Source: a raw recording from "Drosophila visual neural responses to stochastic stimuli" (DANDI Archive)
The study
The authors change ion channel expression in single cell types of the fly motion-detection circuit and ask how the timing of excitatory and inhibitory inputs sets speed tuning. T4 (light edges) and T5 (dark edges) are direction-selective; Mi1 is an excitatory input to T4.

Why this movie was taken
It is one of many recordings from manipulated and control flies, not chosen for what it shows. This living female overexpresses the potassium channel slowpoke in Mi1. T4 and T5 carry GCaMP6f, brighter when calcium rises (two-photon, 930 nm). Left: fluorescence, fixed contrast. Right: dF/F against each pixel's 25th percentile in the clip, -34.4% (black) to +376.5% (white), dim pixels damped. The clip covers 0 to 59.69 s in 195 frames, each averaging 4 raw frames (raw 1-780 of 12762; 13 Hz assumed, a header says 3 Hz), so fast changes are blurred. The session included isolated bars, but stimuli and their times in this clip are unknown. Frames appear already motion-corrected: expect black margins, jumps and possible edge artefacts. Stripes or uniform flicker are probably stray stimulus light. Scale not recorded; orientation may be rotated or mirrored.

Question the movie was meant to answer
When and where does calcium change in T4 and T5 neurons during a visual-stimulus session when Mi1 overexpresses slowpoke?

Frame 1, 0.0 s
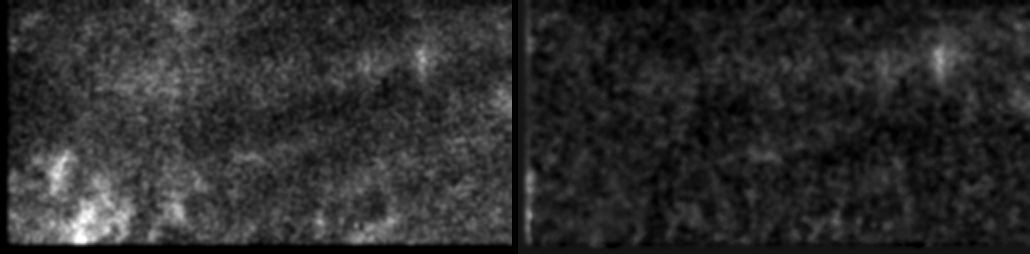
T4 and T5 neurons compute the direction of local motion in the fly's optic lobe. T4 dendrites in the medulla collect columnar inputs reporting light increments, with Mi1 a major excitatory one, and T5 dendrites in the lobula do the same for dark edges. Both send axons to the lobula plate, where terminals sort into four layers by preferred direction. Direction selectivity depends on excitation and inhibition arriving at different times. Slowpoke is a calcium-activated potassium channel, so extra copies in Mi1 probably curtail or speed its depolarisation and thereby shift T4's speed tuning. T5 lacks direct Mi1 input and would be expected to change less.

At this moment most of the labelled neurites sit near baseline calcium. One compact site is clearly elevated in dF/F, with a fainter neighbour beside it and another weak patch farther away; the small size suits a few terminals or dendrites responding locally, although one frame cannot separate evoked from spontaneous activity. The brightest fluorescent cluster, at the opposite end of the tissue, barely registers in dF/F, so it reflects dense neurites, strong GCaMP6f expression or high resting calcium rather than a rise. A darker oblique band may separate neuropil layers, but T4 and T5 cannot be told apart here.

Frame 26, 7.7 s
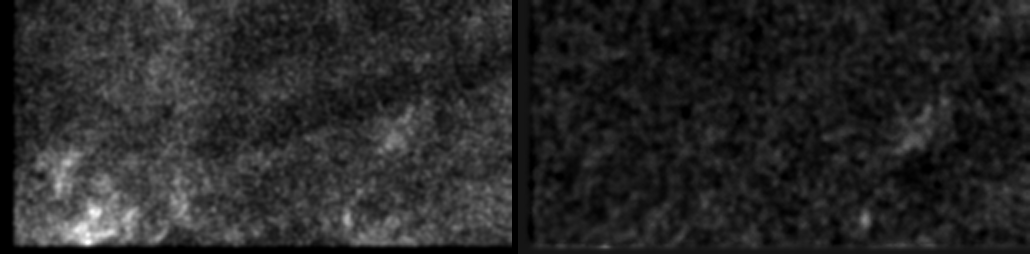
Calcium rises in the T4/T5 neurites are local and weak, and different sites take turns while most of the tissue stays quiet. The site that was active at the start, on the far side of the dark band, is near baseline about a second later. By then a small oblique group on the other side of the band is elevated; it began rising within 0.6 s and fades by about 3 s. A compact spot at that group's end rises again from about 6.2 s and stays up for roughly two seconds. A broader patch bordering the band peaks at 5.2 s, is back near baseline at 6.8 s, and is up again now.

Becash the patch returns in the same place while the brightest cluster stays steady, a tissue shift is an unlikely cause. GCaMP6f generally decays within hundreds of milliseconds, which fits separate bouts for the patch but means the spot is probably driven repeatedly or for longer. Five other flies of the same dataset show no shared strong response in these seconds, so weak local input or spontaneous firing is more likely than a strong moving edge, although stimulus times are unknown. Such local bouts say nothing about slowpoke.

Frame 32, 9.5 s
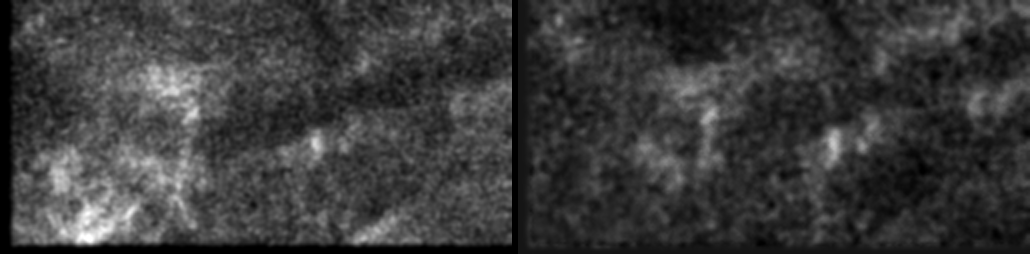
Calcium activity changes from scattered local bouts to a near-concurrent rise across much of the T4/T5 neurites. The earlier patch beside the dark band and its small companion spot fade through about 8.6 s. From 8.9 s neurites on both sides of the band brighten, and the rise extends along one border beyond the earlier patch to a compact site that is strong by 9.2 s. A separate column of neurites, faintly visible at 8.3 s, strengthens over the same period, and its broader branch at one end is clearest at 9.5 s, as part of the stretch beyond the band is already weakening.

This staggered recruitment within about 0.6 s would fit a moving or wide-field stimulus driving many columns, probably with different delays, although frame averaging blurs the order. A change of focal depth remains a real alternative here: new structures appear in raw fluorescence while a neighbouring pocket darkens. The earlier confidence against tissue movement should not extend to this event.

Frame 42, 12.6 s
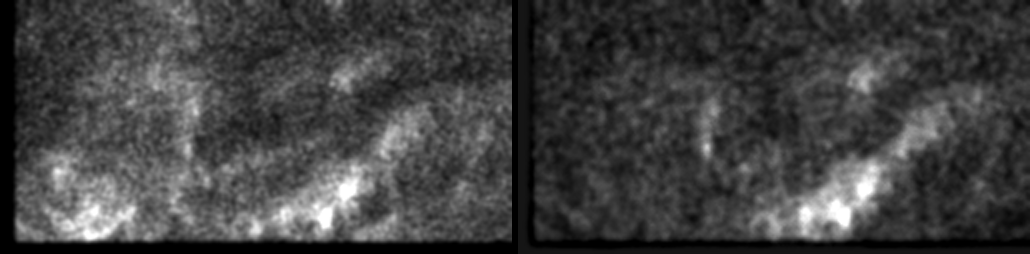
T4/T5 activity first passes between separate sites and then becomes a front that moves outward along the tissue, away from the dense cluster, in the strongest calcium rise so far. The compact site on the band's border fades by 10.5 s, while neurites farther along the border brighten into a patch that lasts past 12 s. The column's branch dips at 11.1 s and recovers at 11.7 s, as calcium climbs in the dense cluster to almost 80% above baseline and at the column's base. By 12.0 s the basal activity has spread sideways, and by 12.6 s a continuous oblique strip is bright well beyond the base. The branch has nearly faded but the shaft remains elevated.

The strip is not on the band's border but in a deeper row parallel to it, whose neurites rise more than twice as much as the border neurites alongside. Recruitment in order fits retinotopic T4/T5 columns driven by a moving edge. Its concentration in one row would fit one lobula plate layer, since each layer receives the axons of only one T4/T5 subtype, tuned to one direction (PMC7240302). The tissue shifts far too little to produce this travel, but the cluster's altered shape leaves a focal-depth change possible, which could affect the size of the rise.

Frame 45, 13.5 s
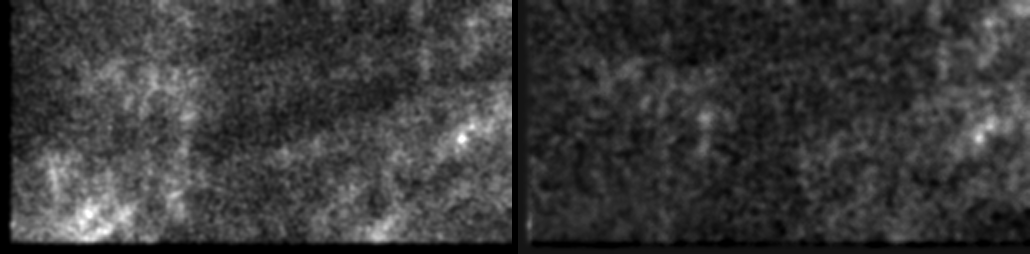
The outward front runs to the far end, and the T4/T5 neurites it leaves behind in the deeper row return close to baseline within about 0.9 s. By 12.9 s the strip has lost its end nearest the column while a broad, still intense core has moved outward. By 13.2 s that core has collapsed to weaker patches, and at 13.5 s a compact site farther along is strongly elevated, with patches across the dark band at the same end. The group across the band therefore does not simply fade; activity there also passes outward, so neurites on both sides of the band join the front. The column's shaft stays elevated.

The front covers the distance from the column's base to the far end in roughly 1.5 to 2 s at a fairly steady pace, which fits an edge crossing retinotopic columns, with GCaMP6f decaying behind it. The dense cluster and shaft hold their positions, so a sideways shift cannot explain the travel. Fine processes around a dark pocket change in raw fluorescence, so a focal change may still have exaggerated the decline.

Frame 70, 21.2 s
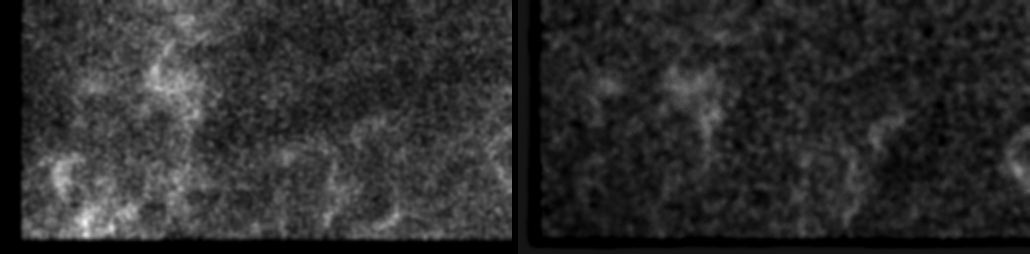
T4/T5 neurites settle into a quieter state, with local calcium rises replacing the travelling front. The far-end sites drop by 14.8 s, rise again weakly at about 15.1-15.4 s, and are low from 16.6 s. The strongest bout comes at 15.4-15.7 s, when a patch beside the column's branch and a border group nearest the column both reach about 150% above baseline. The border group then stays weakly active from 17.2 to 19.7 s. The column's shaft remains elevated throughout, and its forked branch waxes and wanes.

Neither the patch nor the border group advances along the tissue, so weak local input or spontaneous firing fits better than a moving edge. The shaft's steady elevation may partly reflect slow focal drift against a low baseline. A curved process at the tissue's far edge appears at about 14 s and keeps its place until now, so it is more likely a real neurite than a momentary motion artefact. At the image edge, though, sustained calcium cannot be told from a change of focus. The margin has just widened and fine processes look rearranged, so these newest shapes should not be read as newly active neurites.

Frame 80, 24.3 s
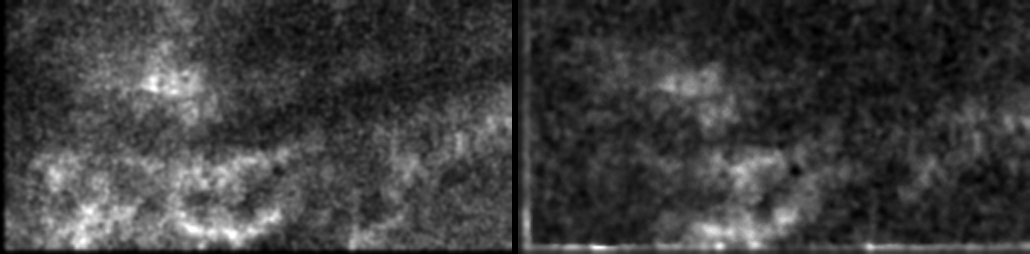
T4/T5 neurites pass from near quiet to a new front that starts at the dense cluster and moves outward. By 22.8 s the column retains only a short, weakly elevated piece of shaft, and border activity is faint. At 23.4 s faint activity appears beside the cluster, and at 23.7 s the cluster itself flares for a single frame to about 70% above baseline. Calcium then rises at the column's base by 24.0 s and strongly around a dark pocket just beyond it by 24.3 s, as the column's branch recovers.

This order matches the outward run at 11.7-13.5 s and would fit an edge reaching retinotopic columns in turn, with GCaMP6f decaying where drive ends. An oblique group toward the far end brightens at 23.4-23.7 s, ahead of the front, so it probably has a separate drive. The cluster's rise shows that its brightness is not purely static, as first suggested. However, the margins shift at the moment of the flare, and the arc around the pocket appears abruptly in raw fluorescence, so new neurites may have entered focus. The curved far-edge process has faded by 22.2 s; loss of calcium and loss of focus cannot be separated there.

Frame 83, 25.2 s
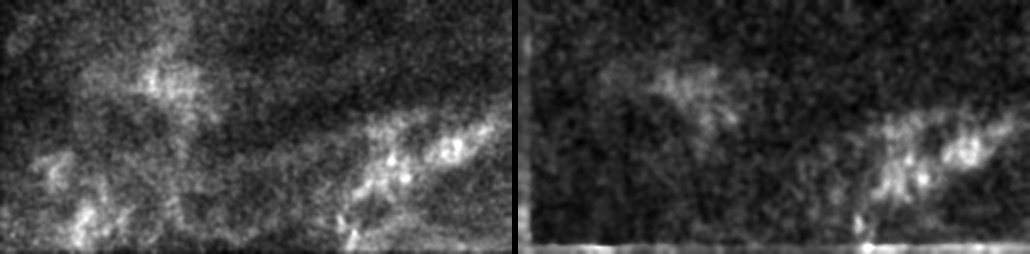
T4/T5 activity travels along the tissue, leaving the neurites around the dark pocket near the column's base and reaching the far end in under a second. The pocket's arc weakens first. By 24.6 s the peak has moved outward along the band's border, while the already faintly active far-end row strengthens. Two roughly parallel rows of neurites are elevated at 24.9 s, and by 25.2 s the far-end groups are strongest and the pocket is near baseline.

This order fits retinotopic columns being driven in turn, probably by a moving edge, with GCaMP6f decaying behind it. It resembles the outward progression at 12-13.5 s, as a repeated stimulus might produce. The two rows could be separate layers, but their T4 or T5 identity is unresolved.

The column's branch stays modestly elevated, and the dense cluster holds its place near baseline, making a large shift unlikely. The ordered handover also makes the pocket's flare more likely real activity than I suggested, though slight focal change remains possible.

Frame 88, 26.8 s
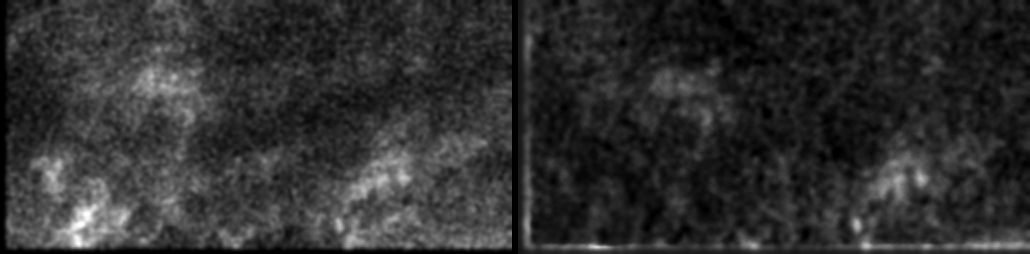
The outward front ends at the far end, and one group of T4/T5 neurites stays active behind it. The outermost group collapses first, falling sharply by 25.5 s and leaving only a faint patch by 25.8 s. The inner group, an arch of neurites around a second dark pocket in the deeper row, dims slowly, from about 190% above baseline at 25.2 s to 140% at 26.5 s, with a few compact spots still bright now. The column's branch also weakens gradually without switching off.

The quick outer loss fits GCaMP6f decay after drive stops. The arch stays elevated for over 1.5 s, longer than that decay alone would usually allow, so it probably still receives weaker input or fires spontaneously. Neurites farther inward, around the pocket near the column's base, were released before the arch, as expected behind a front moving outward. The arch is therefore better read as a local, stationary remainder than as evidence against a travelling edge. The dense cluster keeps its place and shape, which makes a large shift or refocusing an unlikely cause of the slow decline.

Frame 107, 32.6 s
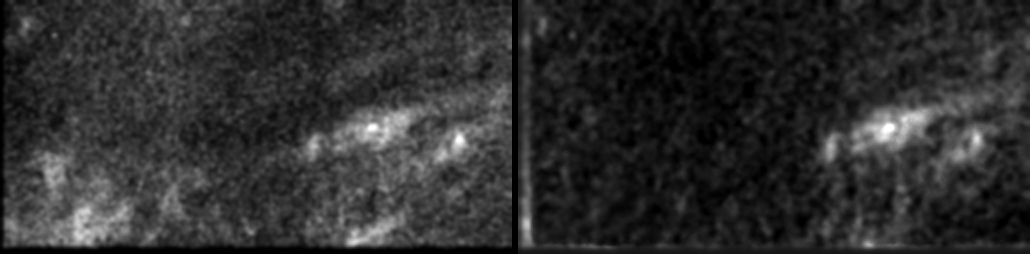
T4/T5 neurites run down to their quietest state so far, then a new front enters from the far end. Calcium in the arch falls slowly, roughly halving in three seconds, and is near baseline by 31.7 s; the column's branch is already gone by 28.6 s. Such a decline outlasts GCaMP6f decay, so it probably reflects waning drive or scattered spontaneous firing. The cluster's steady shape makes slow focal drift a weaker explanation.

At 32.0 s neurites at the outermost end, across the dark band, switch on. By 32.3 s they are joined by a compact site in the deeper row and by neurites on the band's border, and by 32.6 s an oblique strip along the border is intense. The arch stays low. Recruitment that begins at the far end and then spreads along the border would fit an edge entering from that side of visual space, opposite to the runs at 12 and 24-25 s. The dense cluster moves only slightly, arguing against a large sideways shift, but it looks dimmer and a streak near the margin appears in raw fluorescence with little dF/F, so refocusing may exaggerate the rise.

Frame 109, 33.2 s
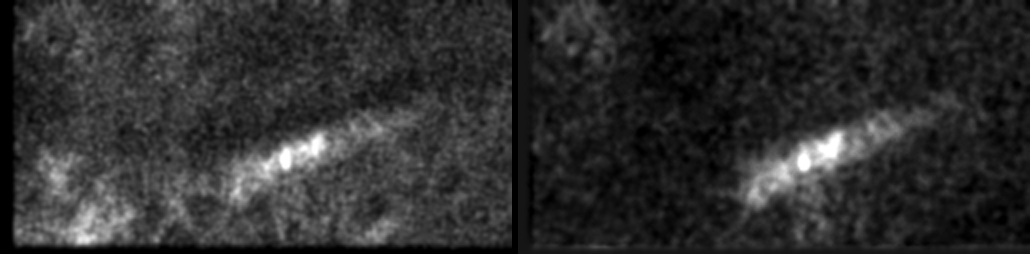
T4/T5 activity sweeps along the border strip toward the dense cluster, with neighbouring neurites switching on in turn within about 0.6 s. The small inner spot at 32.6 s strengthens almost in place by 32.9 s, while the strip's original peak is still bright. By 33.2 s that peak has dimmed, the inner site is intense alongside a new neighbour further inward, and the strip now reaches closer to the column's base. The separate outward site drops by 32.9 s.

This inward order is the reverse of the outward runs at 12-13.5 and 24-25 s, and would fit an edge crossing retinotopic columns the other way. The neurites responding most are also different: the first outward run peaked in the deeper row, whereas this run is confined almost entirely to the row beside the band. Lobula plate layers 1 and 2 carry T4/T5 axons tuned to front-to-back and back-to-front motion (PMC5582866), so the two rows are probably neighbouring layers of opposite preference. The dense cluster keeps its place and the margin moves opposite to the sweep, so a sideways shift is an unlikely cause. Tilting focus remains possible, as a process near the margin dims in raw fluorescence.

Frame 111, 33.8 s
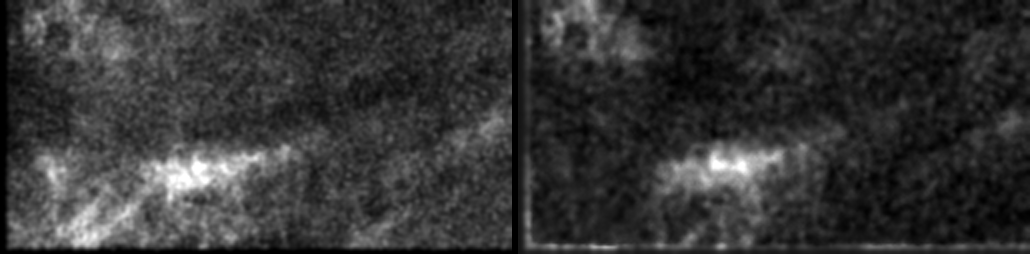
T4/T5 activity keeps sweeping inward toward the dense cluster, with neurites ahead switching on as those behind lose calcium. At 33.5 s the outer part of the strip is already fading while a broad site at its inner end becomes intense. By 33.8 s the active stretch has moved inward again, is less intense overall, and spreads weakly into processes on its cluster-facing side. Recruitment with fading behind supports an edge driving retinotopic columns in turn, with GCaMP6f decaying once drive passes.

Neurites across the dark band also rise, first as compact spots and then as a ring around a dark pocket, while a far-end row rises at 33.5 s and weakens by 33.8 s. One narrow edge would not easily reach all three, so a wider stimulus, other layers or spontaneous activity may contribute.

The cluster stays put, so sideways shift cannot explain the travel. However, a streak joining it to the strip sharpens in raw fluorescence with little dF/F, and the strip's angle changes, so refocusing probably contributes.

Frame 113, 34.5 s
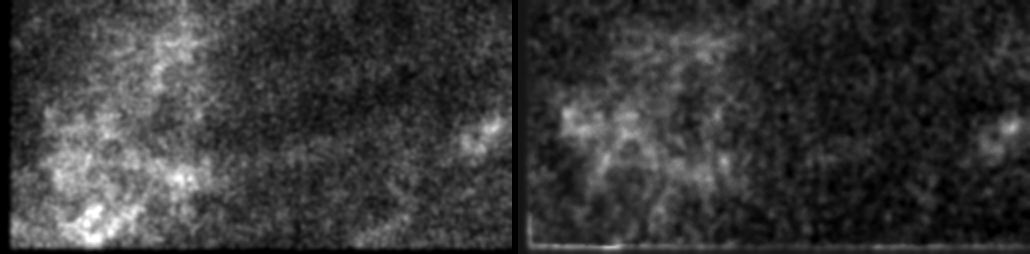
T4/T5 activity completes its inward run: the neurites of the intense strip lose most of their calcium within about 0.6 s as the rise passes to neurites on the cluster-facing side of the column. At 34.2 s the strip's outer part has nearly faded and its inner end is still active, reaching further toward the dense cluster. By 34.5 s only weak patches remain there, and a broader, weaker rise covers the tissue beside and across from the cluster, with the column and its branch modestly elevated.

Fading from the outer end with gain at the cluster end fits GCaMP6f decaying behind a passing edge whose front has simply moved on. The far-end row, however, strengthens at 34.2 s and stays up as a compact site at 34.5 s, so it probably has a separate drive, such as another layer or part of visual space, or fires spontaneously.

The ring across the dark band is gone from raw fluorescence by 34.2 s, and the diffuse column emerges there as the margin shifts. Refocusing therefore probably accounts for part of the spread, although the dense cluster and far-end row hold their places.

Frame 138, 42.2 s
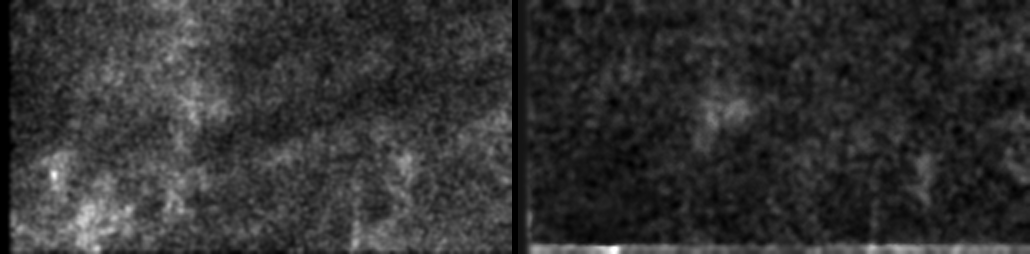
T4/T5 neurites drop back to sparse calcium activity once the inward front leaves. The front's last activity, at the cluster end of the tissue, is still bright at 34.8 s and mostly gone by 35.1 s. The far-end row is elevated until about 36.6 s and then faint. After that no front crosses the tissue; small sites take turns instead. A compact site to one side of the column is active at 35.7 and 36.9 s, drops by 38.2 s and is up again from 40.3 to 41.2 s. Another, on the column's shaft beside the dark band, appears by 38.2 s, peaks at 39.7 s at about 140% above baseline, falls by two thirds at 40.9 s, rebounds within 0.6 s and is declining now. A third, farther along the column's line, is up from about 36.6 to 38.2 s.

Such isolated, recurring sites fit spontaneous firing or weak local input to single columns better than a travelling edge. The forked process toward the far end is less certain: an oblique streak near the margin gives way to an upright one beside it in raw fluorescence as the margin widens, so refocusing or movement may have brought it in.

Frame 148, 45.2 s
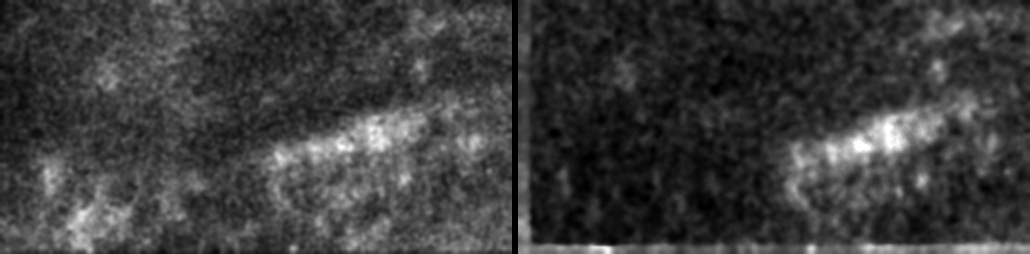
T4/T5 neurites stay nearly silent for about 2 s, then a new front enters from the far end and an oblique strip beside the dark band switches on within about 0.6 s. Until 44.3 s, only the site on the column's shaft and a compact neighbour are weakly and variably elevated, probably through spontaneous firing or weak local input. A far-end group across the band then brightens, peaking at 44.6 s. At 44.9 s a far-end part of the deeper row and the border neurites rise together, and by 45.2 s the border strip is intense along most of its length. By then the far-end group has weakened and the shaft site is gone.

The start at the far end and the row involved both repeat the run at 32-33 s, so the same visual drive is likely to have reached the same columns. The strip at 12.6 s lay in the deeper row and is a different group. The dense cluster moves only slightly, but the margin shifts and a curved process at the strip's inner end appears, so refocusing may contribute. The forked process vanishes by 42.8 s, returns at 44.3 s and vanishes within 0.3 s, strengthening the focal explanation.

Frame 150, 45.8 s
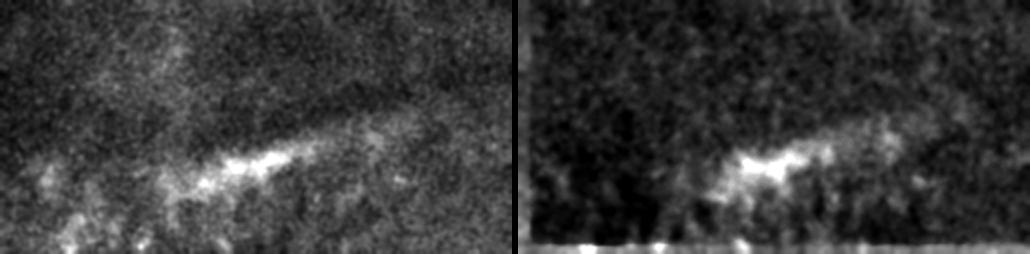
T4/T5 activity runs inward along the border strip toward the dense cluster, each stretch of neurites switching on as the one behind it loses calcium. The peak leaves mid-strip, reaches a compact inner site by 45.5 s and has passed further inward by 45.8 s, where it is broad and intense while the outer half is fading. A descending process ahead of the peak rises faintly before the main activity arrives, probably a branch joining the active layer. The deeper row rises about a third as much as the border strip.

The sequence repeats the inward run at 33 s in the same row, so an edge crossing the same retinotopic columns again is likely, with GCaMP6f decaying behind it. A second inward run confined mostly to this row supports its preference for that direction. The far-end group across the band fades over the same interval.

The tissue itself shifts by only about a tenth of the distance the peak travels, so sideways movement cannot explain the run. However, the dense cluster dims and the branches change shape in raw fluorescence, so refocusing may alter the strip's form and amplitude.

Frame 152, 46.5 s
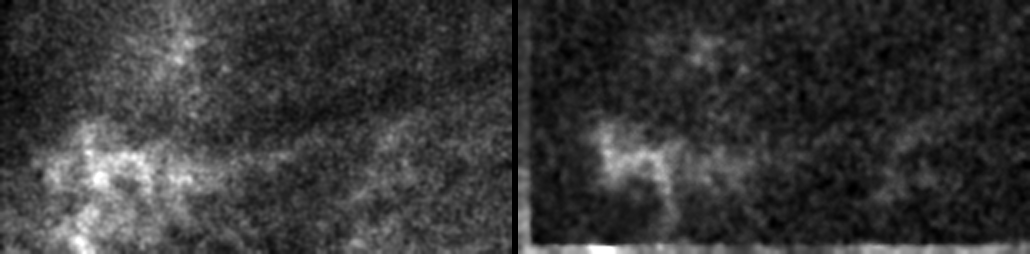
T4/T5 activity finishes its inward run: the strip's neurites lose most of their calcium within about 0.6 s while those closest to the dense cluster switch on. At 46.2 s the outer half has nearly faded and the rise is broader and weaker at the inner end. By 46.5 s it has moved on to an arc of neurites beside the cluster, leaving only a weak remnant behind. The descending process stays in place and strengthens, so it probably belongs to the cells now being recruited.

Trailing loss with leading recruitment again fits an edge crossing retinotopic columns and GCaMP6f decaying behind it, much as at 33-34.5 s. The smaller dF/F need not mean weaker drive, because neurites near the cluster may start from brighter baseline fluorescence.

A faint rise also appears across the dark band. There and around the cluster, diffuse fluorescence increases and dark pockets emerge, so refocusing probably contributes to the final shape, but a sideways shift would not leave the descending process where it was.

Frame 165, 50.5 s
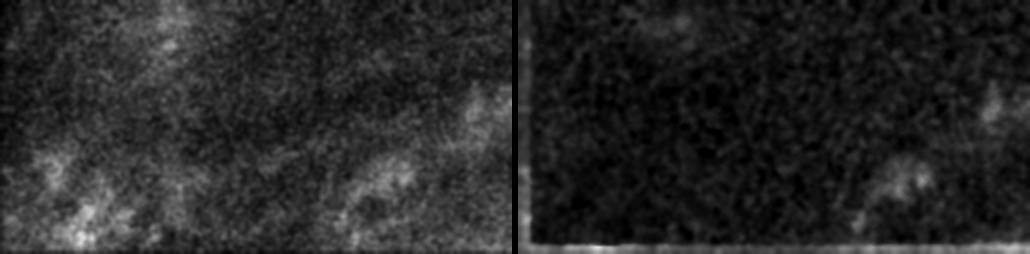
T4/T5 neurites finish the inward run at the cluster end of the tissue, and activity then settles in a far-end group that rises slowly and stays up. At 46.8 s the front has moved past the arc to neurites still closer to the tissue's cluster end, while upright neurites across the band rise too. By 47.1 s these have lost most of their calcium, leaving a faint diffuse rise that is gone by 48.6 s. GCaMP6f decay after the drive ends explains the fast drop.

From 48.6 s the arch around the far-end dark pocket becomes active again, at about 70% above baseline. This is the same group that stayed active after the outward run at 25 s. A compact site further outward strengthens by 49.8 s. Neither advances as a front, so weak sustained input or repeated spontaneous firing fits better than a passing edge, and the recurrence points to something particular about these neurites or their inputs.

The upright neurites fade by 49.8 s, and the cluster dims in raw fluorescence. Losses at one end with gains at the other could also come from a slowly tilting focal plane, so the far-end rise is only moderately secure.

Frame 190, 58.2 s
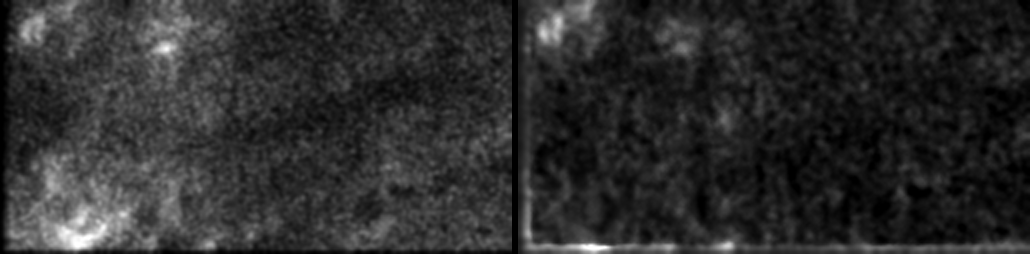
T4/T5 neurites stay in weak, sustained activity for several seconds without any sweep, and then a new group switches on. The arch falls to about a third of its peak by 52.0 s, partly recovers around 54-56 s and is nearly gone by 56.9 s. Its outward neighbour keeps most of its calcium until 53.5 s, dips at 53.8 s, returns to about 70% above baseline and falls to baseline by 57.2 s. Upright neurites across the dark band rise from about 52.5 s and are still active now.

This slow waxing and waning outlasts GCaMP6f decay, so it probably reflects weak ongoing drive or repeated spontaneous firing rather than a passing edge.

From 57.5 s a compact group beyond the upright neurites, at the cluster's end of the tissue, rises within about 0.6 s to a strong peak at 58.2 s. It could be newly driven columns, and the speed of this rise suggests so. However, the cluster becomes brighter and more curved in raw fluorescence while fine far-end processes blur away, which fits a tilting focal plane. Refocusing could therefore explain much of the far-end loss and some of this gain.

